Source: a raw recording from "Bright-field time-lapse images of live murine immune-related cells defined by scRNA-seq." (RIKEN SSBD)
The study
The depositors filmed single live mouse cells in bright field, then isolated each with an automated cell picker and profiled it by single-cell RNA sequencing, which gave its type. One set covers three cell lines (T cell, leukemia, hematopoietic progenitor), apparently imaged as a mixture (inferred from the file name); the other covers primary blood CD4+ T, CD8+ T and B cells.

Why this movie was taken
It is one of many recordings in a collection pairing a cell's appearance over time with its sequencing-defined type. This cell was assigned to the hematopoietic progenitor line. No treatment, stimulus or control is recorded; medium, temperature and substrate are unknown. Single greyscale panel, transmitted light, Nikon Ti2-E inverted microscope, 20x objective, one focal plane; brightness is optical contrast and depends on focus, not a reporter. 30 frames, 1 min apart, 0 to 29 min, none dropped or averaged. The field is a 32 x 32 µm crop, enlarged 4x to 400 x 400 pixels (0.08 µm per pixel), with fixed contrast. The crop appears re-centred on the cell in each frame (inferred), so travel cannot be measured and neighbours or debris may shift. Any other cell in view is of unknown type.

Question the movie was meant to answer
No specific question is recorded for this movie; in general, what do the shape, outline and internal texture of a cell of this type look like over half an hour, and do they change?

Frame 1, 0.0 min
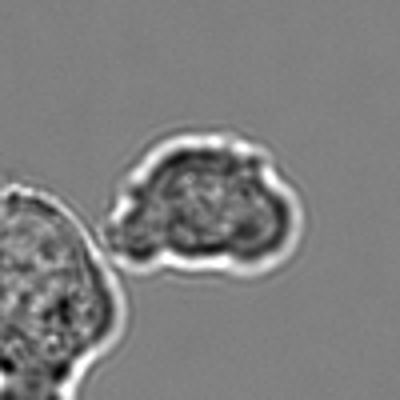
The cell is a mouse blood progenitor, a line assigned by sequencing after filming, and its shape depends on the actin cortex, a thin actomyosin mesh under the membrane. In progenitors and other white cells generally, myosin tension rounds the cell up, while local actin growth or a weakened cortex lets the surface push out as lamellae or blebs. When those activities segregate to opposite ends, the cell polarises and can crawl, with a contractile tail at the rear. With no stimulus recorded, the movie probes how much the outline and interior remodel spontaneously over half an hour.

The cell starts out deformed rather than round, about 14 by 10 µm, so its cortex is not under uniform tension. It carries a broad, smooth lobe at one end and a narrower, ruffled process at the other, which reaches a larger neighbour of unknown type and appears to touch it. Shallow indentations separate these lobes from the body. The process could be a tail, an exploratory protrusion or an adhesion to the neighbour; one frame cannot give the direction of movement. The mottled centre probably includes the nucleus and crowded organelles, though no nuclear boundary is clear. The continuous, sharply defined edge suggests an intact membrane, with no obvious sign of death.

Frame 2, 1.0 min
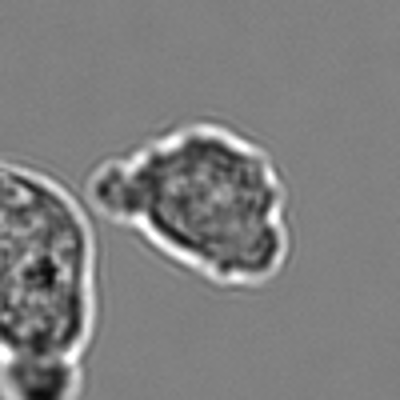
The progenitor turns about 30° as a unit in this first minute, so much of its apparent reshaping is rotation: its outline and its internal mottling swing through the same angle. Nothing, including the neighbour, is holding its orientation firmly. On top of the turn, the cortex remodels at both ends, so it is active rather than holding a fixed deformed shape. The ruffled process facing the neighbour has become a rounded knob, roughly 3 µm across, set off from the body by a narrower neck. At the far end the broad lobe has shrunk to a smaller bulge behind a sharp notch, while the flank between them has straightened. Myosin contraction at the neck and notch, with cytoplasm pushed into softer cortex at both ends, would explain this pattern; a bleb or a uropod-like tail could both give such a knob. A slight tilt may add to it.

The knob now faces the neighbour across a very narrow gap and shows no drawn-out tether, which weakens the case for firm adhesion there. The neighbour has changed shape too, its facing side flattening, so the shifting contact reflects both cells.

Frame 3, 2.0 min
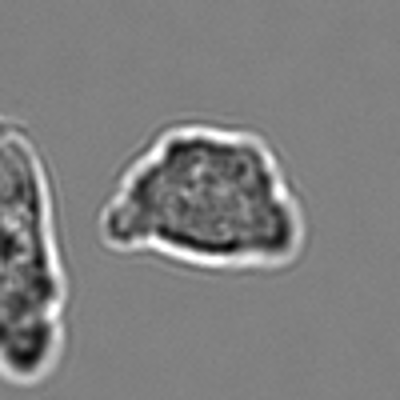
The progenitor keeps its two-ended layout while its cortex smooths the joins. The knob persists but is smaller, its neck broadening into the body, and the deep notch beside the far bulge has opened into a shallow shoulder. Cytoplasm and cortex are probably flowing back into the knob's base as local tension relaxes. The line joining knob and bulge has swung by roughly 20°, carrying the straight flank with it, so part of the apparent reshaping is the whole cell turning. Persistence through this turn makes a short-lived bleb somewhat less likely than a tail-like process, though the knob could still be a retracting bleb.

The progenitor and its neighbour are now about 4 µm apart with no visible tether, so any contact was weak or brief. The neighbour has also reshaped, with a constriction setting off a bulge at one end. Because the crop is re-centred, either cell could have moved away.

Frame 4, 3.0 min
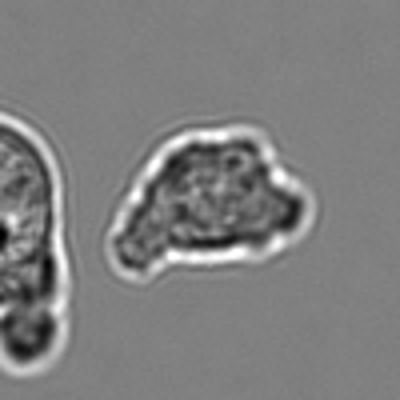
The progenitor keeps pushing cytoplasm into both ends while its whole body turns. The process facing the neighbour has not retracted: its neck has filled out on one side, making a blunt finger about 3–4 µm wide that merges smoothly with the flank, with an indentation left only on the other side. This weakens the retracting-bleb reading. The far bulge has become narrower and more prominent behind a renewed notch, so cortical tension there has probably risen again locally.

Some of the swing is rotation. The flat flank and granules inside the cell have turned together by roughly 15°, whereas the line joining the two ends has swung slightly further, so the ends are also being remodelled. A dark spot with a bright rim, possibly a vesicle, is clearer than before, though a focus shift could explain that.

Neither end has become dominant, and the gap to the neighbour is little changed, so a directed crawl is not evident. The neighbour's constriction now sets off its own end lobe more sharply.

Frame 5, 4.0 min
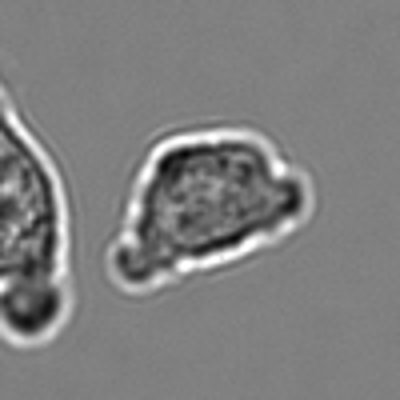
The progenitor is remodelling the bases of both end processes while keeping their overall layout. The indentation on the flat-flank side of the finger has largely filled, and a new notch has pinched in on its opposite side, turning the finger back into a rounded knob. The notch beside the far bulge has also deepened. Both constrictions now border the same domed side of the body, facing a nearly straight flank. Actomyosin tension along the dome's edges could squeeze cytoplasm into the two ends, but that is a guess from shape alone.

Whole-cell turning is smaller this time: the flank, the interior and the line joining the ends all swing by about 10–12°, too little to move a notch from one side of the neck to the other. The knob's return shows that its neck can re-form within a minute, so smooth merging at 3 min was not lasting incorporation into the body.

End-to-end length and the gap to the neighbour barely change, so there is still no clear front or rear. The neighbour keeps its constricted end lobe, now rounder.

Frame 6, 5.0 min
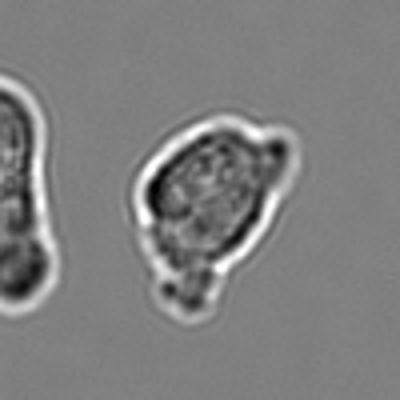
The progenitor turns by about 30–35°, a swing as large as its first-minute turn but in the opposite sense, while its cortex rounds the body into an egg shape. Both ends and the formerly straight flank swing together and the tip-to-tip distance barely changes, so most of the displacement is rotation. Remodelling is superimposed: that flank now bows outward, and the smooth knob has become a broader, lumpy process with two dark foci. These may be small folds or packed granules, or parts of the process at another height.

The process's sharpest indentation has moved back to the flank side, while its opposite base has opened into a gentle slope. Cortical tension is probably shifting around the neck rather than forming a stable ring. The far bulge spreads sideways into a shallow cap, with its notch now shallower. A simple bleb is less likely to become this uneven, but ruffle and tail remain possible.

The process no longer points at the neighbour, and the gap has roughly doubled to about 6.5 µm, so nothing suggests the neighbour holds or guides it. The neighbour keeps its end lobe, but its constriction has softened.

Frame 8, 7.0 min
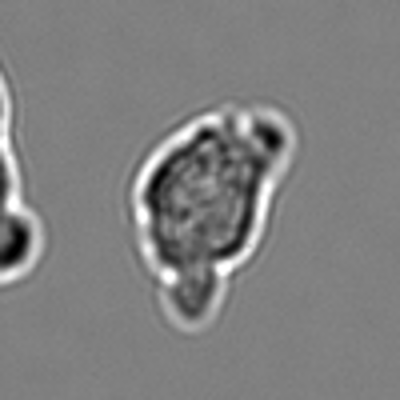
The progenitor now pinches both ends off from its body more sharply, probably because cortical tension has become stronger or more evenly spread around their bases. The process's neck has indentations on both sides by 6 min, and they persist at 7 min. This weakens my 5 min suggestion of tension shifting around the neck and leaves room for a ring-like constriction. The process itself becomes a smooth cone and its two dark foci disappear, which fits transient folds better than lasting structures, though they may have left focus.

The far bulge rounds up with notches on both sides at 6 min, then becomes lopsided: a deep cleft cuts in beside the domed side while its other base merges with the flank. The cell lengthens by about 1 µm and turns only slightly, so remodelling dominates. Competing ends still give no clear front or rear.

The neighbour re-forms its constriction and rounded end lobe across a wider gap, so such necking does not require contact.

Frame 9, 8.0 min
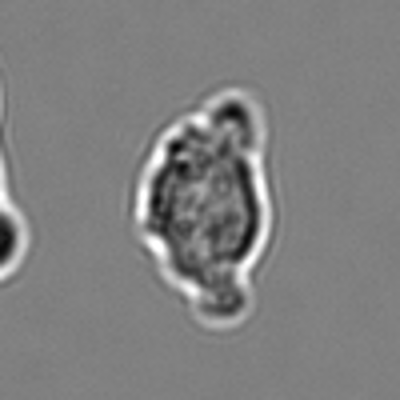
The progenitor relaxes part of the constriction at each end while new tension seems to deform its domed side. The deep cleft beside the far bulge has opened into a shallow notch, and the bulge is again a broad, rounded cap with a mild indentation on the flank side too. The process changes from a cone to a blunt, sideways-skewed foot. Its notch persists on the flank side, but the other has spread into a long slope, so the ring-like neck I allowed at 7 min now looks unlikely to be stable; uneven cortical tension fits better.

Along that slope, the domed side has collapsed inward below a distinct corner. Nearby edge texture is coarser, with doubled dark lines and new dark foci toward the bulge, possibly slackened, folded cortex or granules brought into focus.

The end-to-end axis swings about 20°, so some change is turning, but opening the cleft and denting the dome require remodelling or a tilt. Length changes little, and neither end dominates. The neighbour is about 1 µm farther away.

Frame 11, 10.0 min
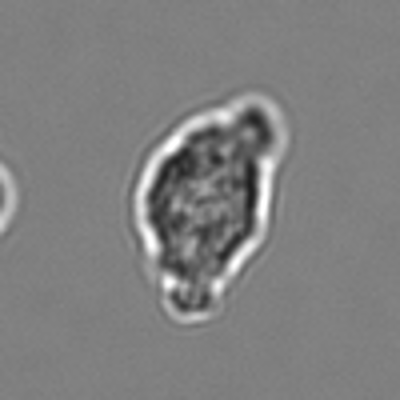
The progenitor keeps its domed side dented at 9 min while a corner already stands out on the opposite flank, so it holds two cortical deformations at once before one of them relaxes. At 9 min the dome is still cut inward beside the process, while the process plumps into a smooth knob leaning toward the flank and the far bulge rounds out. By 10 min the dome has refilled into a smooth curve, so the 8 min collapse was reversible, and the flank keeps its corner with a straight slant down to the process. Tension may be easing on the dome as it builds on the flank, but the overlap argues against a single tense patch travelling around the body.

The process becomes boxy, with two dark foci and notches on both sides, so paired constriction recurs but does not last. Similar foci came and went after 5 min, which again fits temporary folds or focus changes.

The end-to-end axis swings back by roughly 20°, after 9 min, and the interior turns with it. Rolling about the long axis could still exaggerate the slant. Length barely changes, and neither end leads. Too little of the neighbour remains in view to judge its shape.

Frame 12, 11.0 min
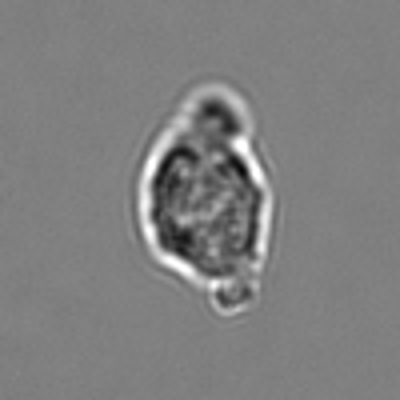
The progenitor mostly turns as a unit this minute, by 25–30°, with comparatively little remodelling. The process, the far bulge and the flank's corner all swing by a similar angle, and length hardly changes. The corner, present since 9 min, has now persisted for at least two minutes, outlasting the dent on the dome; the cortex can therefore hold some deformations longer than others, whatever keeps them there.

Some reshaping remains. The process narrows into a small knob that nearly continues the flank's line, with its main indentation on the domed side, where the adjoining edge has straightened. Its two dark foci persist, so they are not always gone within a minute.

At the far end, a dark arc now bounds part of the granular body beneath a paler neck. This may be a fold, or organelles kept out of the bulge, though the bulge's softer contrast suggests it lies at another height. Neither end leads, and the neighbour has left view.

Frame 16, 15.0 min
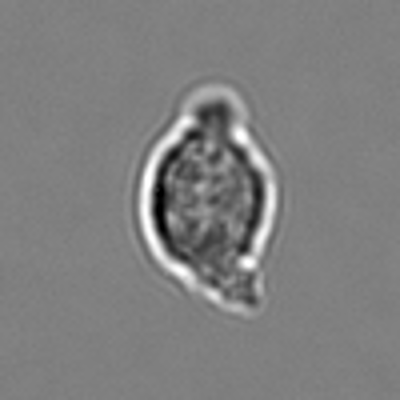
The progenitor now remodels both ends on a nearly steady axis, with only about 5° of net swing, so whole-cell turning explains little of the change. At 12 min the far bulge loses its neck and becomes a cone continuous with the body, while the domed side turns angular. By 15 min the dome and flank have smoothed into an oval and the bulge is again a rounded cap with notches on both sides. Cytoplasm can evidently pass freely between bulge and body, and renewed tension at its base probably rebuilds the neck. The dark arc is gone by 12 min, so it was not a lasting barrier.

The process swells, then shrinks to a knob at 13 min. A thin web fills its domed-side base at 14 min, and by 15 min it is a pointed, textured beak notched only on the flank side. This angular form favours an actin-supported ruffle or tail over a pressurised bleb. Length is almost unchanged, and neither end leads.

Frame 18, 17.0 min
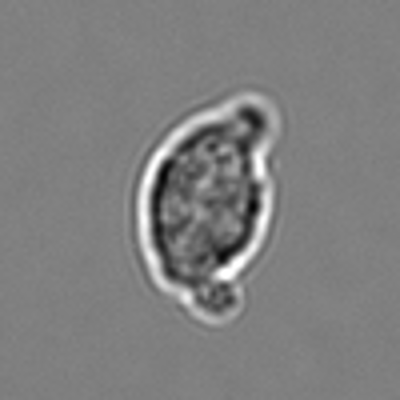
The progenitor first reshapes its ends, then turns largely as a unit. By 16 min the process has lost the sloping web on its domed side, turning from a beak into a boxy lobe with notches on both sides. By 17 min it is a rounded, granular knob about 3–4 µm wide. The web's cytoplasm and cortex were probably drawn back into the body or process. This rounding undercuts the support I took at 15 min from the beak's angular form: the process alternates between ruffled and rounded states, though its textured interior still argues against a simple, newly formed bleb.

The far bulge loses its dome-side notch by 16 min but keeps the flank-side one, then narrows and leans toward the flank, suggesting uneven tension rather than a closing ring. A pale spot beneath a dark crescent inside it may be a vesicle or a fold.

The axis swings about 20°, mostly after 16 min, with length nearly unchanged. Neither end becomes a clear front.

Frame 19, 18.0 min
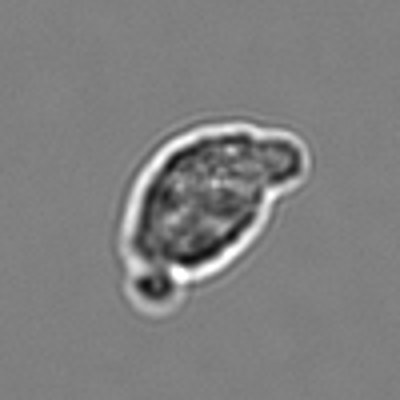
The progenitor makes one of its fastest turns, about 35°, matching the 5 min swing, while cytoplasm shifts within its two ends. The body and both ends swing the same way with tip-to-tip distance almost unchanged, so the cell is mostly rotating as a unit and is probably only loosely held by the substrate.

The far bulge fills into a blunt finger about 3–4 µm wide, its mottled interior running continuously into the body. The pale spot and dark crescent are gone, so a stable vesicle there is less likely than a fold or a focus effect. A sharp notch remains at its flank-side base, with only a slight one toward the dome, again fitting uneven cortical tension.

The process instead becomes a smaller, darker knob with notches on both sides of a narrow neck. Renewed tension at its base may be squeezing cytoplasm back toward the body, but its broader, softer halo suggests it has also tilted out of focus. It remains attached, and neither end leads.

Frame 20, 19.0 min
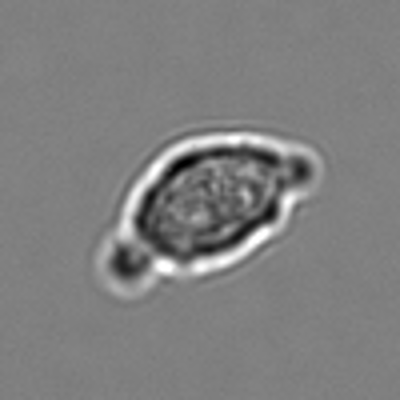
The progenitor lengthens by about 1 µm within a minute even as its far finger shrinks to a dark knob about 2 µm across. The body has extended toward that end, as if it absorbed the finger's base, while becoming narrower into a smoother oval. Because tip-to-tip distance grew, the finger was not simply pulled in. Cortical tension has probably risen along the sides, squeezing the body longer while the finger's contents merge back through a base that was open at 18 min. The flank keeps a corner beside the knob while the domed side runs almost straight onto it, so tension there still looks uneven.

The process remains a dark, necked knob with notches on both sides, so this constriction has now lasted at least a minute. Both knobs have soft halos beside a sharp body edge, suggesting that they lie outside the focal plane; some of the far finger's apparent loss could therefore be roll or tilt.

The axis swings about another 15° in the same direction. The two ends now look more alike, which argues further against a stable front and tail.

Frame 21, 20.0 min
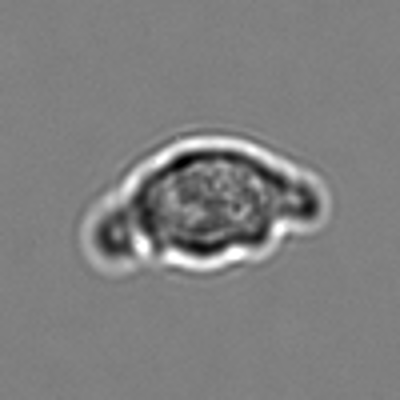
The progenitor refills both end knobs and now concentrates its indentations on the flank, so cortical tension is probably stronger or more localised there than on the dome. The far knob broadens from about 2 to 3 µm and gains a paler interior, so the retraction seen at 19 min was quickly and partly reversed. Cytoplasm could have flowed back in, though a roll bringing the knob nearer focus would look similar.

The process loses its dome-side notch, and the dome forms a nearly continuous arch onto both ends. The flank instead cuts a sharp cleft beside the process, a deeper notch beside the far knob and a new shallow dent between them. The process's two-sided neck, which I noted as persisting at 19 min, was therefore short-lived, again fitting uneven tension rather than a stable ring.

The axis turns nearly 20° with length unchanged. Neither end leads.

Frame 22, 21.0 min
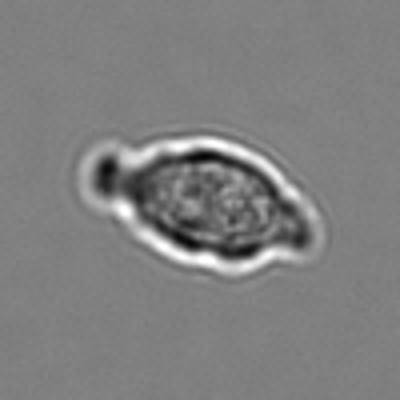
The progenitor turns while shifting the constriction at one end from its flank toward the dome, so the flank-weighted tension I proposed at 20 min was at most brief. The end that was set off by the deepest flank cleft becomes a smaller, dark knob on a short neck: the cleft opens to a shallow indentation, a new notch cuts in on the dome side, and the pale interior disappears. Renewed tension around its base could be driving cytoplasm back into the body, though a tilt out of focus would also darken it.

The opposite knob broadens at its base into a cone that runs smoothly from the dome, keeping only a softer flank-side notch. Its neck has probably relaxed, letting knob and body merge.

The line between the ends swings nearly 30°, but dark patches inside the body seem to turn only about 20°, so remodelling of the ends adds to whole-cell rotation. Length is nearly unchanged, and neither end leads.

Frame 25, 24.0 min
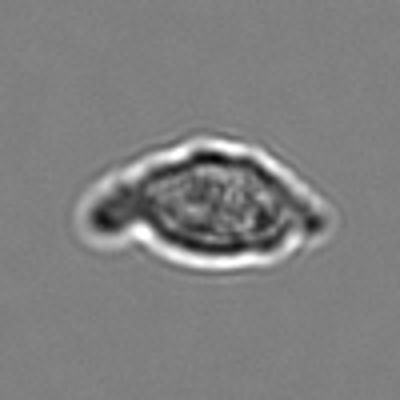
The progenitor stretches to its greatest length so far, then bends and refills one end while drawing the other down to a point, its body turning only slightly. Tip to tip it gains about 1.5 µm by 23 min, reaching roughly 20 µm with its narrowest body yet, before giving back about 0.5 µm. Its projected area hardly changes, so cytoplasm is probably being squeezed lengthwise as the sides tighten.

The knob that was necked at 21 min first keeps a narrow tip, but its neck thickens by 22–23 min and the dome-side notch fills. By 24 min it is a blunt finger about 3 µm wide, bent toward the flank, with a sharp new cleft on that side. Cytoplasm and cortex have probably flowed back into the neck, and renewed flank-side tension may now be bending it. The squeezing I suggested at 21 min was therefore short-lived at most.

The opposite cone shrinks to a small point continuing the dome's edge, though tilt could exaggerate this. The dome becomes angular while the flank bows smoothly outward.

The line between the tips swings nearly 20°, fastest in the last minute, but internal patches turn much less, so this is mainly remodelling. The larger finger could become a tail or a front, but no direction of travel is evident.

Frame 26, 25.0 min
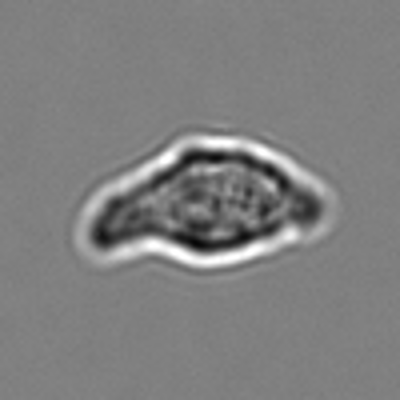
The progenitor opens the base of its bent finger and merges it with the body, so the flank-side tension I suggested at 24 min was brief or has eased. The sharp cleft spreads into a shallow, wide curve, and the neck widens to about 4 µm. Mottled cytoplasm now runs continuously from the body into the finger, making one long taper. Granules may have entered as the neck relaxed, though a small tilt could also bring more of them into focus.

The opposite point refills to a blunt, dark knob about 2 µm across, so both ends fill together instead of changing in opposite ways. The body between them becomes more angular, with a flat-topped dome and a corner midway along the flank, probably reflecting uneven cortical tension.

The internal patches and the line between the tips both turn only about 8°, so whole-cell rotation does not explain the refilling. Length is nearly unchanged. The tapered end is clearly larger, but this alone does not identify a front or tail.

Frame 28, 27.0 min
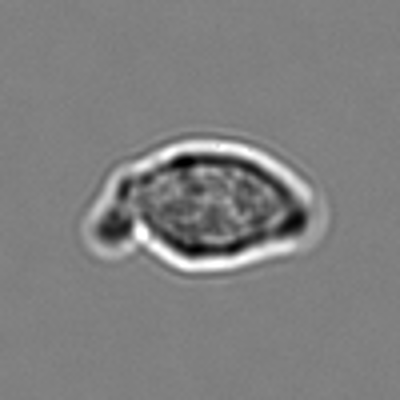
The progenitor pulls cytoplasm out of both ends and into its body, though not in step. At 26 min the tapered finger is already shrinking to a dark knob behind a renewed flank-side notch, while the opposite end still swells into a blunt lobe about 3 µm wide with pale, granular contents. By 27 min that lobe has collapsed to a dark wedge almost flush with the body. The finger is now a hooked knob about 2–3 µm across, joined by a narrow strip along the dome side and undercut by a deep flank cleft.

The body fills into a plumper oval and the cell shortens by roughly 1.5 µm, fairly evenly over the two minutes: the finger accounts for the first part, the collapsing lobe for the second. This fits contraction returning cytoplasm to the body, although tilt could also shorten the outline. The cleft's return means the flank-side tension I called brief at 25 min is recurrent at this neck. Net axis turning is under 10°, so remodelling dominates, and retraction at both ends argues against a settled front and tail.

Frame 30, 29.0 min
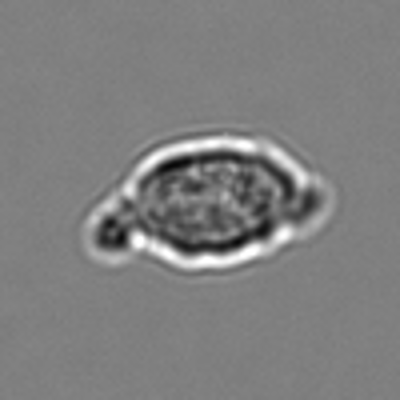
The progenitor re-forms a necked knob at each end while its body stays a plump oval, so the retraction I described at 27 min was partly reversed at one end. There, the wedge that lay almost flush is a small point with a flank-side notch at 28 min, then a soft knob about 2 µm across with notches on both sides. The cell regains about 1 µm of length, nearly all in the last minute as this knob reappears. Cytoplasm has probably been pushed back out through a tightening base, though its blurred edge suggests it lies outside the focal plane and a tilt could expose it.

The hooked knob keeps its flank cleft throughout and gains a dome-side notch by 28 min as the dome's shoulder fills out. Its pale centre within a dark rim could be a fold, vesicle or focus effect.

The axis turns under 10°, so remodelling dominates. Over 29 min the cell never rounds up or settles on a front and tail: its two-ended layout persists while necks repeatedly form and relax, and it ends longer and narrower than it began, roughly 19 µm from tip to tip against 15. Its intact outline and textured interior show no obvious sign of death.

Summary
The progenitor's shape reflects a balance between cortical tension and outward push of its surface; in T cells, losing the actin nucleator Arp2/3 lowers cortical tension and replaces flat protrusions with transient blebs (PMC7028084). No molecule was labelled, so actomyosin's role here is inferred. At 0 min the cell lies against a larger neighbour, with a ruffled process and a broad lobe at opposite ends. A 4 µm gap has opened by 2 min, and the neighbour has left view by 11 min. Both ends persist, but their necks form and relax within a minute or so, as if tension shifts locally and cytoplasm moves in and out (far finger shrunk to a knob at 19 min, partly refilled at 20). Beneath this, the cell slowly elongates, from about 15 µm at 0–2 min to 20 µm at 23 min, narrowing by about a fifth at nearly constant projected area. It shortens by about 1.5 µm from 25 to 27 min as both ends draw in, and necked knobs stand at both ends again by 29 min. The cell also turns as a unit, in steps of up to 35° a minute (1, 5 and 18 min). No stable front or tail emerges, and the continuous edge and textured interior give no obvious sign of death.

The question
Partly answered. For this cell, outline and shape clearly change: a lobed body at 0 min, an egg with a lumpy process at 5, an oval with a beak and cap at 15, an arch with two knobs at 20, a long spindle at 23, and a plump oval between knobs at 29. What endures is the two-ended plan and sharp body edge. The interior stays mottled throughout, and its pattern turns with the outline from one minute to the next, but individual dark foci and pale spots come and go, and one focal plane cannot separate moving organelles from folds, tilt or defocus. This shape is not typical of the line: in three other recordings of it, cells stay mostly near-round (length about 1.1 times width, against 1.7 here), with at most brief knobs. Four cells cannot show how common the form is, and re-centring hides any migration.

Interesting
1. The cell turns one way and then back. After an initial 30° turn in the other sense, outline and interior together swing by roughly 120–130° from 1 to 12 min, hold, then return between 16 and 21 min, ending close to the starting line at 29 min. The cell may pivot on a weak attachment, steer while crawling, or be moved by fluid. I am confident of the rotation, because internal texture follows it, but not of the cause. Uncropped films with surface beads and flow tracers would test this.

2. Necks recur at the same two ends, often on one side only. The ends may have lastingly softer cortex, or the body may be squeezed around a stiff nucleus; the slow lengthening and narrowing would fit rising tension along the sides. Cultured human blood progenitors can form a front and a uropod, a shape that needs actin (PMC2794375), so a stalled or competing polarity is another possibility. I am confident of the recurrence, not the cause. Actin, myosin and nuclear reporters in z-stacks, with myosin or Arp2/3 inhibition, could separate these explanations.

3. Necking is not tied to this cell type. The neighbour forms a constricted end lobe (clear at 5 min) and re-forms it at 7 min after separation, and a leukemia cell whose file name gives the same plate keeps a similar dark, necked knob through much of its recording, while other progenitors rarely do. Necking may therefore reflect cell state or local conditions more than lineage. Confidence is low, with so few cells. Scoring necks in many sequenced cells on different substrates would test it.

